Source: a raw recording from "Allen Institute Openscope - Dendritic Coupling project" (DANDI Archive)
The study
The authors image layer 2/3 or layer 5 pyramidal neurons in visual cortex of awake, head-fixed mice, at two depths at once, while the mice view Gabor-patch sequences and natural movies whose patterns are sometimes violated. It asks whether coupling between apical dendrites and somata depends on how well visual input matches predictions.

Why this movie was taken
It is one excerpt of many sessions, not chosen for its content. Male mouse 635489 (Cux2-CreERT2;Camk2a-tTA;Ai93, 161 days), area PM; two-photon GCaMP6f in layer 2/3 pyramidal neurons, brighter when calcium rises with activity. Left: nominal 38 µm, aimed at apical dendrites (may include upper somata). Right: nominal 173 µm, aimed at cell bodies. Contrast is fixed over time but set separately per panel; a bright cell can ghost at the same spot in the other panel. 'Rotate' Gabor block throughout (four 0.3 s images, 0.3 s blank, every 1.5 s); surprise sequences 7.9-10.6 and 30.4-36.1 s. Running speed is about 0 throughout. 160 frames, 0-50.17 s, about 0.32 s apart, each averaging 3 raw frames (9.5 Hz), which blurs fast events. Motion-corrected and denoised by the authors; cropped, shrunk, gamma 0.7. Scale not recorded.

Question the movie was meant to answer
Does activity at either depth change over time, and does any change relate to regular or surprise sequences or to the other plane?

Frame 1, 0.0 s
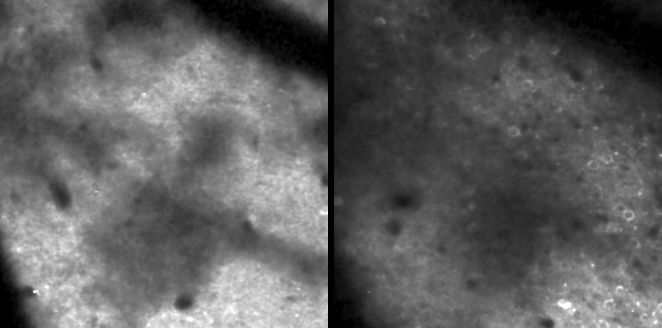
Layer 2/3 pyramidal neurons of area PM are being sampled at two levels: a superficial plane where their apical tufts branch, and a deeper plane aimed at their somata. In cortex generally, basal and perisomatic dendrites receive much of the feedforward drive, while tufts near the pia receive much of the feedback from higher areas. Spikes and dendritic events admit calcium, which GCaMP6f reports within tens to hundreds of milliseconds before the signal decays. The experiment asks whether tuft and soma activity change together, and whether violated sequences alter this.

At this moment the mouse is still and no surprise sequence has begun. The superficial neuropil glows as a nearly continuous felt, because fine processes are too densely packed to resolve. Blood vessels lack the indicator and stay dark, and the broad blurred dark areas are probably shadows of overlying pial vessels. In the deep plane, several somata form rings because GCaMP6f is largely excluded from the nucleus, so they look healthy and mostly near rest. A brighter group near the lower edge includes one especially bright soma-sized spot, which may be active, or may simply express more indicator or have a filled nucleus; one frame cannot distinguish these.

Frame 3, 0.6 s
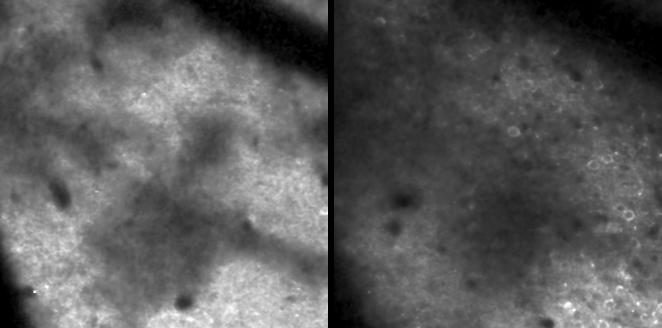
The bright deep-plane neuron near the lower edge is coming down from a calcium transient that began before the movie started. Its signal loses most of its height within 0.3 s and changes little more by 0.6 s, while neighbouring ring-shaped somata stay nearly constant. This settles the earlier doubt: high expression or a filled nucleus alone would not fade this fast, so the cell had probably just fired a burst. As firing stops, pumps and exchangers clear the calcium and GCaMP6f releases it, a decay that takes a few hundred milliseconds in other cortical recordings. As this cell quiets, a diffuse patch elsewhere among the lower deep somata brightens by 0.6 s, so activity passes to other elements.

In the superficial plane, a small cluster beside the dark lower-left margin also fades to a point, perhaps a dendritic process or small soma quieting. It lies far from the deep cell laterally, so the shared timing is no evidence of coupling. The neuropil at both depths also falls, by about 5 per cent, which fits lower summed activity in many fine processes. No surprise has occurred yet, and one decay with an unseen onset cannot be tied to a particular Gabor image.

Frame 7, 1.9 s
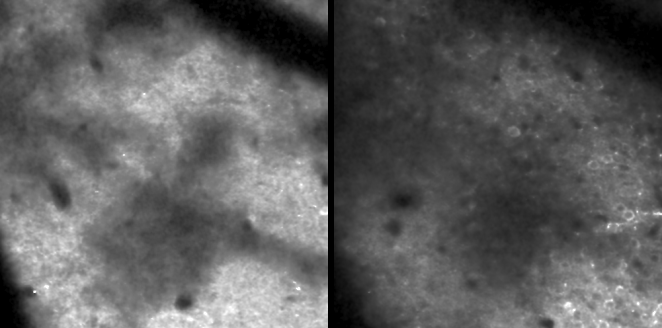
A set of thin, beaded processes in the deep plane has just taken up calcium. They run beside the ring-shaped soma near the right margin, one stretch reaching the field edge and another lying on the cell's other side. They were barely visible at 1.6 s and are bright by 1.9 s. Such a fast rise along lengths of process suggests dendrites, perhaps basal or oblique, invaded by back-propagating spikes or a dendritic event, though an axon is possible. The adjacent soma brightens too, but much less and mainly on the two sides that face the processes, so they may pass over it and belong to a neuron out of plane; this soma as their source is not excluded.

In the superficial plane, small points brighten together near the same margin and farther below. Those at the margin could be branches of the same neuron, other active dendrites, or bleed-through where positions match. The point farther below lies several cell widths from the deep processes, so bleed-through cannot put it there; it is either a branch of the same neuron or a coincidence.

Meanwhile the diffuse patch among the lower deep somata, bright at 0.6 s, has faded. All this precedes any surprise, so surprise did not trigger it.

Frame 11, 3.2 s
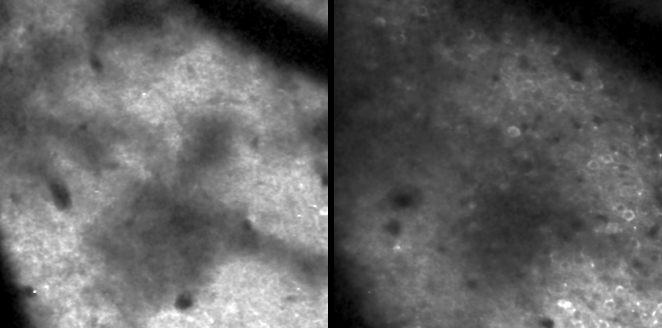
The dendrite-like processes beside the deep soma at the right margin have cleared their calcium. They stay bright at 2.2 s, drop sharply by 2.5 s and are nearly gone by 3.2 s, as expected after one brief event.

In the superficial plane, the small point near the lower right fades over the same interval. It does not overlie the bright deep processes, so bleed-through from those is unlikely, but one shared rise and decay cannot show that they belong to the same cell. Other points close to the right margin instead keep brightening to about 3.2 s, so they follow input of their own, and the superficial spot that does overlie the right-margin process outlasts it.

Other deep-plane elements now take over: small spots flash at 2.5 s, another, below the dark vessels, appears by 2.8 s, perhaps dendrites crossing the plane, and the isolated mid-plane soma brightens modestly. By 3.2 s the lower-group soma that was bright at 0 s jumps back to the same level, so it has probably fired again. The neuropil at both depths also swells, from about 5 per cent below its usual level at 0.6 s to 4 to 8 per cent above it at 3.2 s, so many fine processes are more active together. All this still precedes any surprise.

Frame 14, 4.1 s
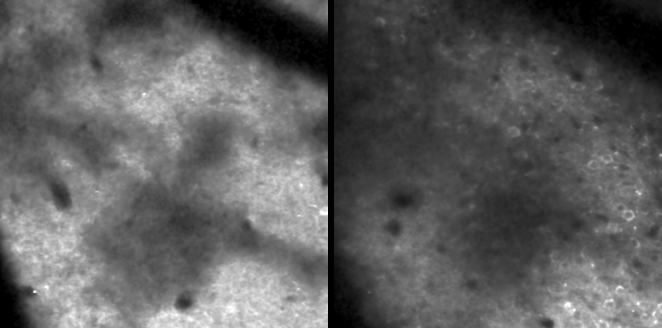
The deep-plane activity from 3.2 s is mostly subsiding. The soma-sized patch in the lower group shrinks to a small bright remnant by 4.1 s, and the spot below the dark vessels is already nearly gone by 3.5 s. An isolated ring-shaped soma near the middle of the plane also dims over the interval but keeps its dark nucleus, so a healthy neuron is probably recovering from a modest burst of spikes. These separate cells decline close together in time, perhaps because they share input or because unrelated events coincide.

A small point near the right side of the deep plane becomes brighter by 4.1 s, as does a superficial point at nearly, but not exactly, the same lateral position. They could be parts of one active dendritic tree or separate processes, and partial bleed-through remains possible.

The superficial neuropil dims only slightly and diffusely. No violated sequence has yet been shown, so these are ordinary fluctuations during regular stimulation, and a single cycle cannot show whether they are visually locked.

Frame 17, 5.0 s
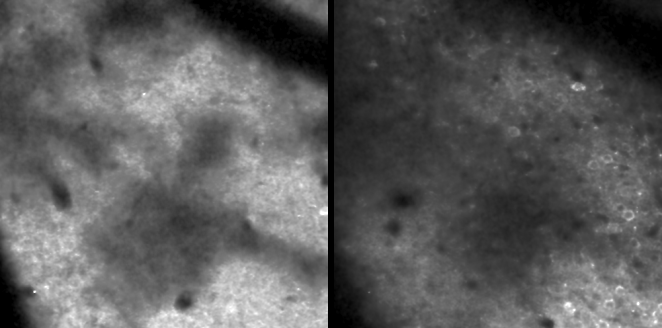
A deep-plane neuron, or two touching neurons, beside a small vessel near the upper right has begun firing. Its soma is a faint ring at 4.1 s, lifts slightly by 4.4 s, jumps by 4.7 s and is brighter still at 5.0 s. A single spike usually gives GCaMP6f a faster rise, so this climb over more than half a second suggests calcium summing across several spikes. The signal stays mostly around a darker centre, as expected for cytoplasmic indicator, while nearby ring-shaped somata barely change, so the drive is selective.

The superficial neuropil directly above shows no matching brightening. That argues against bleed-through, but not against tuft activity, because the tuft may be laterally displaced or lost among dense processes.

Meanwhile the deep point near the right side, bright at 4.1 s, fades by 4.7 s, and its near-counterpart in the superficial plane also looks weaker; shared dendrites or partial bleed-through both remain possible. The sequences are still regular, so surprise cannot explain this onset.

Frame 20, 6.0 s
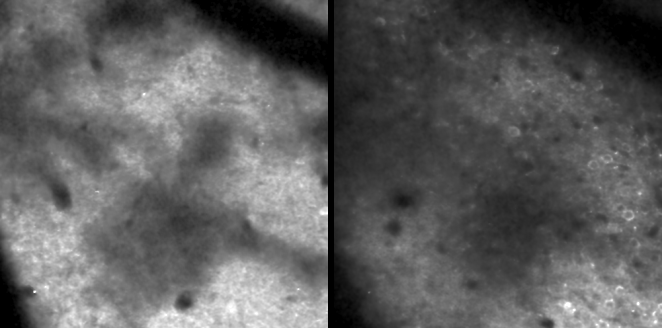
The deep-plane neuron, or touching pair, beside the small vessel has stopped its burst. Its calcium signal loses most of its height between 5.0 and 5.4 s and is a faint ring again by 5.7 s. The fall is quicker than the stepwise climb before it, which fits several spikes adding up and then firing ending abruptly, leaving pumps and exchangers to clear the calcium. The quick return to a dark-centred ring also suggests a healthy cell.

A small, isolated deep element at the upper left, also bright at 5.0 s, is nearly gone by 5.4 s. The two lie far apart, so shared input or coincidence could explain their common timing. The lower-group soma begins a slow, modest rise by 6.0 s, well before any surprise.

In the superficial plane, small points beside the right margin weaken too, but they do not overlie either deep source and cannot be assigned to those neurons. The neuropil at both depths was at a low point, 4 to 6 per cent below its usual level, during the burst and recovers by 6.0 s, so no widespread tuft event accompanies the somatic burst. Stimulation remains regular, which makes this a useful pre-surprise baseline.

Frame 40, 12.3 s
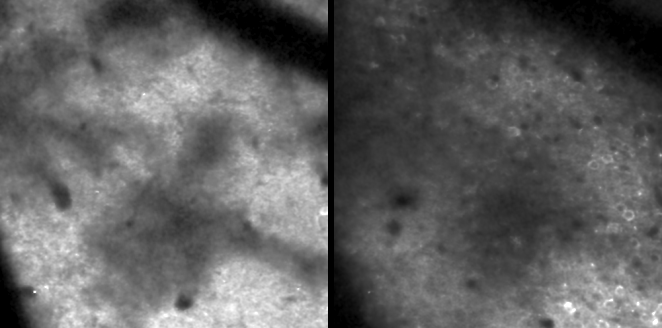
A deep-plane neuron in the lower group fires strongly during the first surprise sequences. Its soma, only modestly bright at 8.2 s, is the brightest object in the plane by 9.2 s and is back near its earlier level by 10.1 s, while the surprise is still running. Such a large, filled-in signal probably reflects a burst of spikes. The timing is suggestive, but the same neuron was active at 0 and 3.2 s under regular stimulation, so surprise is not required.

The superficial plane does brighten, by about 14 per cent, exactly above this soma, where a bright cell is expected to ghost, so this cannot be read as tuft activity. A second superficial point, about four cell widths to one side, rises with it, and nothing at that position in the deep plane follows. This point could be a displaced dendrite of the same neuron. A short superficial process elsewhere is bright at 10.1 s and dim by 11.4 s.

Other deep neurons act separately. Part of the right-margin beaded processes lights at 7.3 s, just before surprise, again with the superficial point at the lower right. A soma near the upper right fires at 9.5-9.8 s, another at 10.7 s, and the isolated mid-plane soma more than doubles at 11.7 s, after surprise. Most somata stay steady, so no population-wide surprise response is visible.

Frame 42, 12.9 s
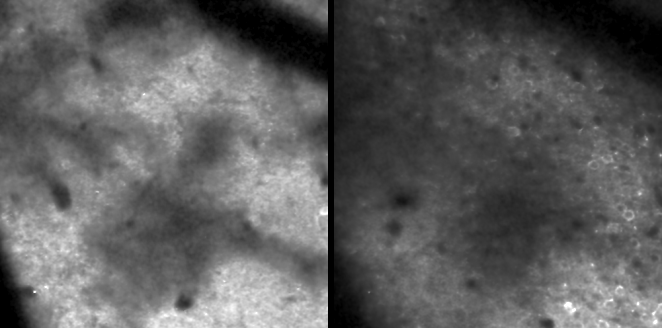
Several deep-plane neurons are quieting as the regular sequences continue. The faint cluster seen at 12.3 s loses most of its signal by 12.6 s and has merged into the background by 12.9 s, so it was probably a brief, weak event in a few processes or a small cell, with calcium now being cleared. The isolated soma near the middle of the plane returns to its faint ring by 12.6 s, completing the decay of the strong transient that peaked at 11.7 s, a fall of about a second. A small element at the upper left fades too.

Two sources in the lower group do the opposite. One at its far-right edge and one beside the strongly active soma brighten to a peak at 12.6 s and are falling by 12.9 s, while that soma itself barely changes, so these neighbours do not simply share its drive.

The superficial neuropil dims by about 5 per cent between 12.3 and 12.9 s, and the deep plane by about as much or slightly more. Because both depths move together, this probably reflects lower summed activity in many fine processes. No superficial structure clearly follows the fading deep cluster.

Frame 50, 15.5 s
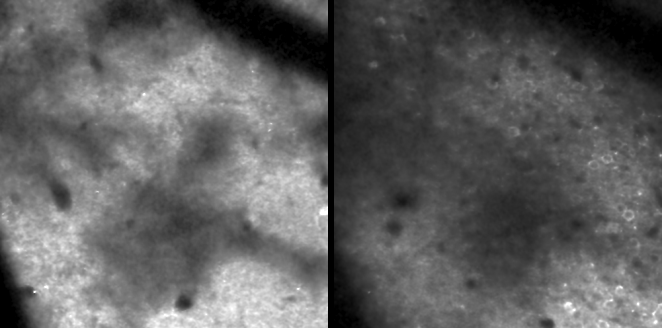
The beaded, dendrite-like processes beside the ring-shaped soma at the deep plane's right margin have fired again together. Both stretches are bright at 13.9 s; the inner stretch fades first and both are weak by 14.5 s, repeating the 1.9 s pattern and rapid decay. Recruiting the same segments together suggests one branch or one neuron. The ring brightens mainly on the side facing the inner stretch, so overlap is likely, though it cannot be excluded as the source. A nearby point flashes earlier, at 13.3 s, so it may belong to another process.

The superficial point at the lower right lights by 13.9 s, peaks at 14.2 s and fades more slowly. It has now followed these deep processes at 1.9, 7.3 and 13.9 s from several cell widths away, too far for bleed-through, so it may be a more distal branch of the same neuron.

The neuron or pair beside the small upper-right vessel also brightens briefly at 13.9 s, and a small upper-left element does so at 15.1 s. In the superficial plane, other points near the right side and the margin spot brighten by 13.9 s and last longer.

Events of unequal size about six seconds apart could be loosely related to the 1.5 s cycle, but most cycles pass without one. None needed surprise.

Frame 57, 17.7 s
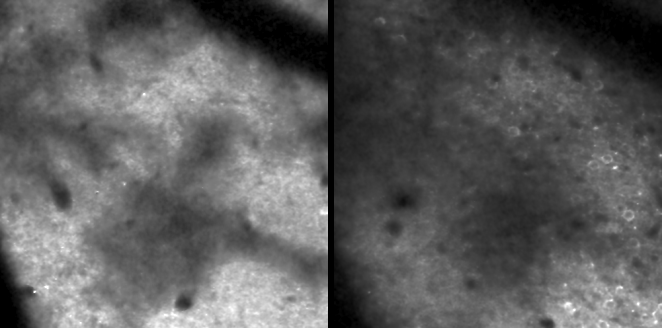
A small cluster beside the dark lower-left margin of the superficial plane has a strong, brief calcium event, peaking at 16.1 s and back near its resting level by 16.7 s. It was already fading from an earlier event at 0 s, so the same process or small soma is probably active again, with no matching change in the deep plane below it.

A short row of superficial elements near the right side, probably stretches of one dendrite or neighbouring dendrites, is losing its calcium signal. The points are still bright through 16.1 s, weaken by 16.4 s and are almost lost in the neuropil by 17.7 s. Since they had brightened by 13.9 s, their activity outlasted that of the deep beaded processes, which cleared within about 0.6 s. Probably they received repeated input rather than one brief event. The spot at the superficial margin also shrinks and dims, so its persistence at 15.5 s did not reflect fixed high expression alone.

In the deep plane, the small upper-left element goes dark by 15.8 s. Later, at 17.7 s, a compact element beside a pair of ring-shaped somata lights up, while those somata change little. It could be a dendrite or the edge of another cell. No matching superficial spot appears above it, so the planes again show separate local events under regular stimulation.

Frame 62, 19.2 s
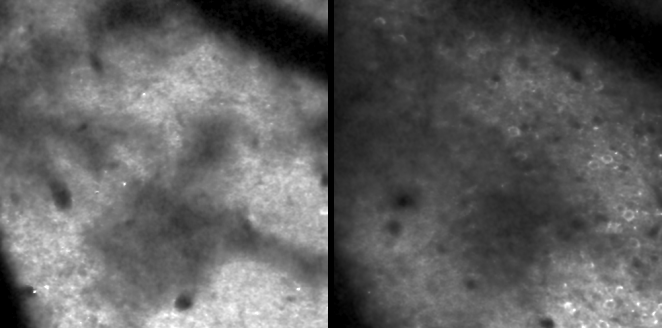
Two small deep-plane elements, probably dendrites crossing the focal plane, take up calcium one after the other. The one beside the paired ring-shaped somata loses most of its signal by 18.0 s, so its event was brief, and both somata stay nearly constant. That makes them unlikely sources, although a weak somatic rise could be missed. A second element, a short distance away and much smaller than a soma, is faint at 18.0 s, bright through 18.3 and 18.6 s, and nearly back to its earlier level by 18.9 s. The staggered timing argues against one shared event filling both, so they probably belong to different neurons or to independently active branches. Neither has a matching flash in the superficial plane.

By 19.2 s the deep beaded processes near the right margin brighten weakly, by about a fifth, and the superficial point at the lower right lights with them, as it did at 1.9, 7.3 and 13.9 s. The repeated pairing of elements too far apart for bleed-through makes coincidence less likely and points to two parts of one neuron, or two neurons sharing input. The surrounding neuropil is almost steady until 18.9 s and just begins to rise at 19.2 s. Activity otherwise remains sparse and local under regular sequences.

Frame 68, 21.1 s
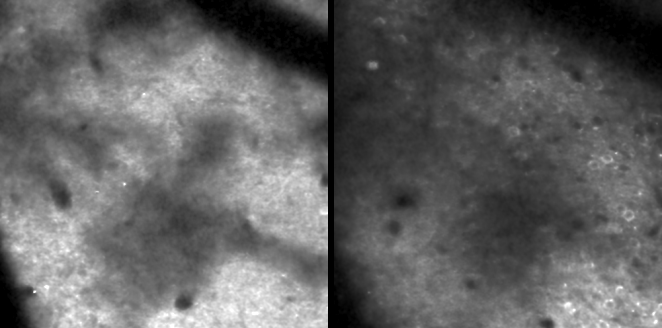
The neuropil at both depths becomes more active. It rises from 19.2 s, stands 5 to 8 per cent above its usual level at 19.6-19.9 s, dips slightly, and rises again at 20.8-21.1 s. In the superficial plane the first rise is strongest in the lower-right patch, and by 20.5-21.1 s a lower-left patch joins. This uneven spread fits summed activity in many fine processes better than a focus change. The sequences are regular, so surprise is not needed.

Against this background, three deep-plane sources fire in turn. A small star-shaped element in the dim central region brightens at 19.6 s, peaks at 19.9 s and is nearly gone by 20.5 s; its arms suggest a dendritic branch point or the edge of a soma just out of focus. A superficial point several cell widths to one side peaks in the same frame, so the two may be linked.

Next, one of the paired ring-shaped somata rises by 20.5 s, peaks at 20.8 s and is largely back by 21.1 s, probably after a few spikes, while its partner changes much less. The response shows that this soma can report activity, which strengthens the view that it did not fire with the compact element beside it at 17.7 s.

Finally, a soma-sized source at the upper left, faint at 20.8 s, is bright and filled by 21.1 s, so a neuron there is probably beginning a burst. Nothing directly above these somata follows them.

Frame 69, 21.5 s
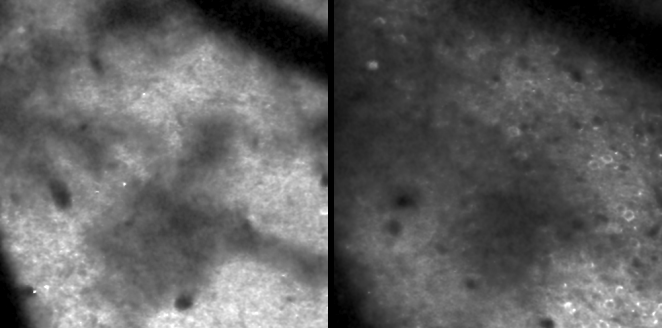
The deep-plane neuron at the upper left holds its calcium signal: its soma, newly filled at 21.1 s, is still compact and clearly bright at 21.5 s. A single spike would usually already be fading, so the cell probably fired several spikes or is still firing, though one further frame cannot separate these. The spot directly above it in the superficial plane shows no matching rise, so this is not shared activity that the movie can detect.

A tiny point near the lower-left margin of the deep plane sits at almost the same lateral position as a bright superficial spot. It was already visible at 15.5 s and has not brightened now, so it is probably a steady ghost of that spot rather than a deep dendrite becoming active.

The neuropil at both depths falls back by about 4 to 6 per cent from its 21.1 s peak, while bright superficial points near the margin persist. The patchy rise of the previous seconds is therefore ending, at both depths together, and the sequences remain regular.

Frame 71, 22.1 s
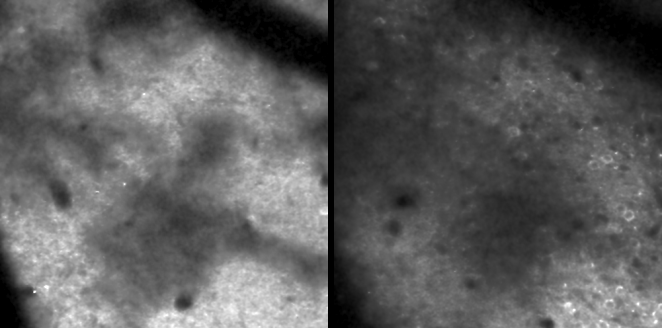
The upper-left deep-plane neuron has stopped firing, and its calcium is being cleared. Its soma is still compact and bright at 21.5 s, falls sharply by 21.8 s and is only a faint outline by 22.1 s. The signal therefore rose quickly, stayed high for roughly 0.3 s and then fell within about 0.6 s, which fits a short burst of several spikes better than sustained firing. The superficial tissue directly above stays steady through the fall as it did through the rise, so no tuft event is visible there, although a laterally displaced tuft could be missed.

The tiny deep point near the lower-left margin and the superficial spot above it both persist almost unchanged, as expected if the deep one is a ghost.

The neuropil at both depths continues down, to 2 to 4 per cent below its usual level at 22.1 s, completing the swing that began at 19.2 s. The drop reaches most of the field in both planes, so it probably reflects lower summed activity in many processes rather than one cell's quieting. Other somata are nearly constant, and the sequences remain regular.

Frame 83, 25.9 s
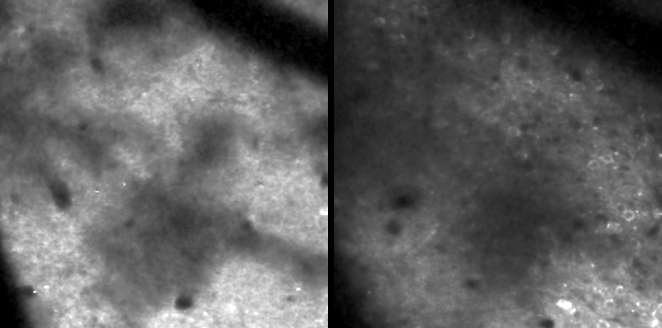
The strongly active neuron in the deep plane's lower group bursts again, now under regular stimulation. Its soma is only modestly bright at 24.6 s, filled and the brightest object in the plane by 25.2-25.6 s, and falling but still high at 25.9 s, so calcium probably summed over several spikes. Because this cell also peaked during the first surprise, the repeat further weakens any claim that violation drove it. A second source at the group's far-right edge also brightens by 25.2 s, perhaps through shared input. The superficial plane brightens by about 10 per cent exactly above the main soma, as a ghost would. The displaced superficial point that rose with this neuron at 9.2 s rises with it again at 25.2 s, which supports a dendrite of the same cell.

At 25.6-25.9 s the beaded processes near the right-margin ring-shaped soma also light up, most strongly the stretch at the field edge, and the superficial point at the lower right rises with them once more. This pairing has now been seen at 1.9, 7.3, 13.9, 19.2 and 25.6 s. The intervals, between 5 and 7 s, are uneven and the amplitudes differ, so a slow irregular drive fits better than a fixed response to each stimulus cycle, and locking to particular images is not shown.

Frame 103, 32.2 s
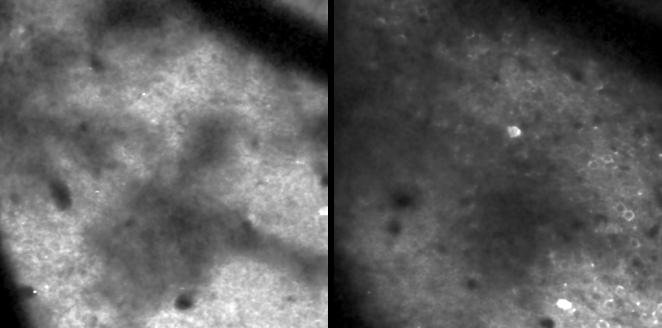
Superficial dendrites respond first around the second surprise block, which begins at 30.4 s. At 30.6-30.9 s short stretches in two distant groups, one near the upper middle and one near the right margin, brighten in the same frame and fade within about a second. In related experiments the violating image is the fourth in the sequence (PMC10860604); if so here, these dendrites lead it and cannot be responding to it.

Two deep-plane neurons then fire strongly. The lower-group neuron had cleared its earlier calcium by 27.8 s, rose modestly at 28.4 s together with its far-right partner, and is filled again by 31.2 s, when the partner does not follow. The isolated mid-plane soma, faint through 31.2 s, is intensely filled by 32.2 s. Lower-group bursts fall in both surprise blocks, but this neuron also fired during regular stimulation.

The superficial plane brightens directly above the lower-group soma, as a ghost would, and the displaced point that accompanied it at 9.2 and 25.2 s rises again, so a dendrite of this neuron remains plausible. The neuropil at both depths rises 4 to 6 per cent at 31.6 s. No superficial change follows the mid-plane soma.

A star-shaped deep element active at 30.0 s, before surprise, flares twice and fades by 32.2 s. The deep beaded processes and their superficial companion flicker once more at 27.1-27.5 s, then fall quiet.

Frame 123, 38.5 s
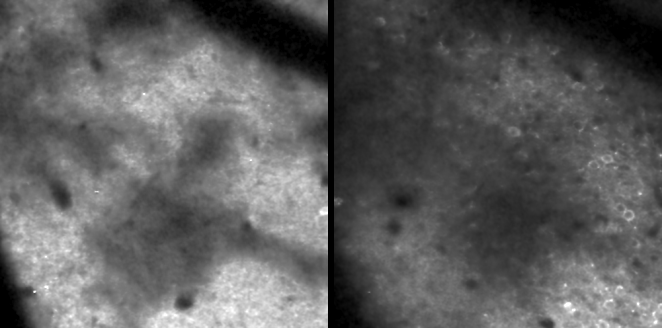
The two deep-plane neurons that burst early in the second surprise block fall quiet while it continues, so neither holds a sustained response to violation. The lower-group soma declines gradually and has lost most of its calcium by 33.1 s. The isolated mid-plane soma keeps climbing after 32.2 s, peaks at 32.5-32.8 s and then falls by more than half within a frame, regaining its dark-centred ring by about 34.4 s; its firing probably lasted close to a second and stopped abruptly.

Other neurons then take brief turns. A source at the far-right edge, slightly above the one that fired with the lower-group soma at 25.2 s, is bright at 35.3 s and gone by 36.3 s; that earlier source brightens alone at 36.9 s. One of the paired ring-shaped somata, which also fired at 20.8 s, nearly doubles at 35.7-36.0 s while its partner stays faint. A compact source toward the upper left is already high at 36.0 s, before surprise ends, stays high to 36.6 s and has faded by 37.5 s. The neuron or pair beside the small upper-right vessel fires at 37.9-38.2 s and is quiet again by 38.5 s.

In the superficial plane, only scattered points change, and none clearly follows these deep bursts. The neuropil stays nearly steady across surprise offset, so no broad tuft response is visible.

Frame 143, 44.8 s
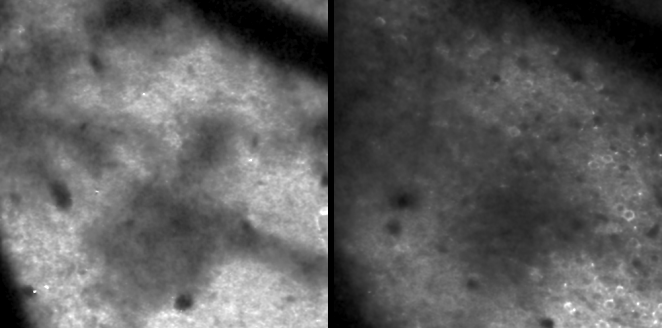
At least six deep-plane sources become active within about half a second, the most concerted activity so far. A soma above the paired rings, an elongated source below the pair (perhaps touching cells), three sources in the lower group and the upper-left neuron that burst at 21.1 s are quiet or nearly so at 38.8 s, rising at 39.1 s and bright at 39.4 s. Most were probably firing bursts, perhaps from shared input or a brief brain-state change. Nearby ring-shaped somata stay nearly steady and the superficial neuropil rises by only about 2 per cent, arguing against motion or a whole-tissue response.

The sources have mostly cleared by 40.1 s. The paired soma that fired at 36.0 s brightens next and peaks at 41.0 s, as the upper-left neuron briefly returns; the soma settles by 41.7 s. One of the three lower-group sources fires again, peaking at 42.9 s, so members of the group can be active alone. A faint patch at the edge of the lower group emerges by 43.9-44.8 s.

Surprise ended about 3 s before the co-activation, so violation is not its immediate trigger. The superficial plane shows only a small distant point and faint brightening over some lower-group sources, as ghosts would give, although a few points near its right side brighten by 44.8 s. The isolated mid-plane soma also dims, but newly visible dark nuclei elsewhere suggest a slight focus change.

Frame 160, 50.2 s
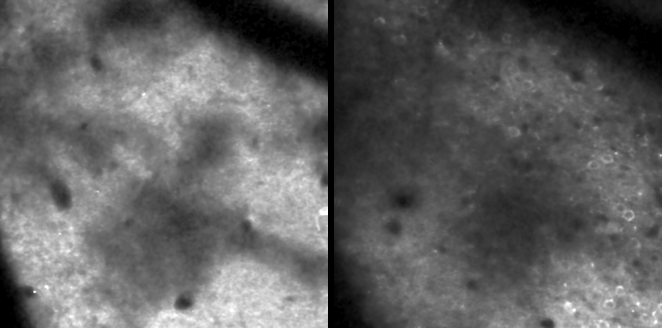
A process in the superficial plane, running down from the bright spot at the right margin, has had a clear calcium event. It is visible at 44.8 s, brightest and traceable further along its length at 45.8 s, faint by 48.3 s and partly bright again by 50.2 s, when the neuropil at both depths also rises by 5 per cent. This is probably a dendrite, with the spot its parent soma or a thicker branch cut off by the field edge. No matching process lights up below it, so this looks like superficial activity rather than bleed-through.

A point beside the central shadow peaks at 45.4 s and fades separately. In the deep plane, the lower-group patch of 44.8 s dims, two small upper-left elements flash at 46.7 s, and a source nearby brightens by 50.2 s.

Across the movie, somata are sparse and mostly asynchronous, while the neuropil at both depths carries a small rhythm at the 1.5 s stimulus period, about 1 per cent in amplitude and peaking late in each sequence, so the tissue does respond to the images. Lower-group bursts occur with and without surprise. The deep beaded processes and a displaced superficial point are repeatedly active together, which is evidence of local coupling or shared input; no population-wide coupling or surprise response is shown. Quiet cells may still have fired, since most single spikes go undetected in this line (PMC8060029).

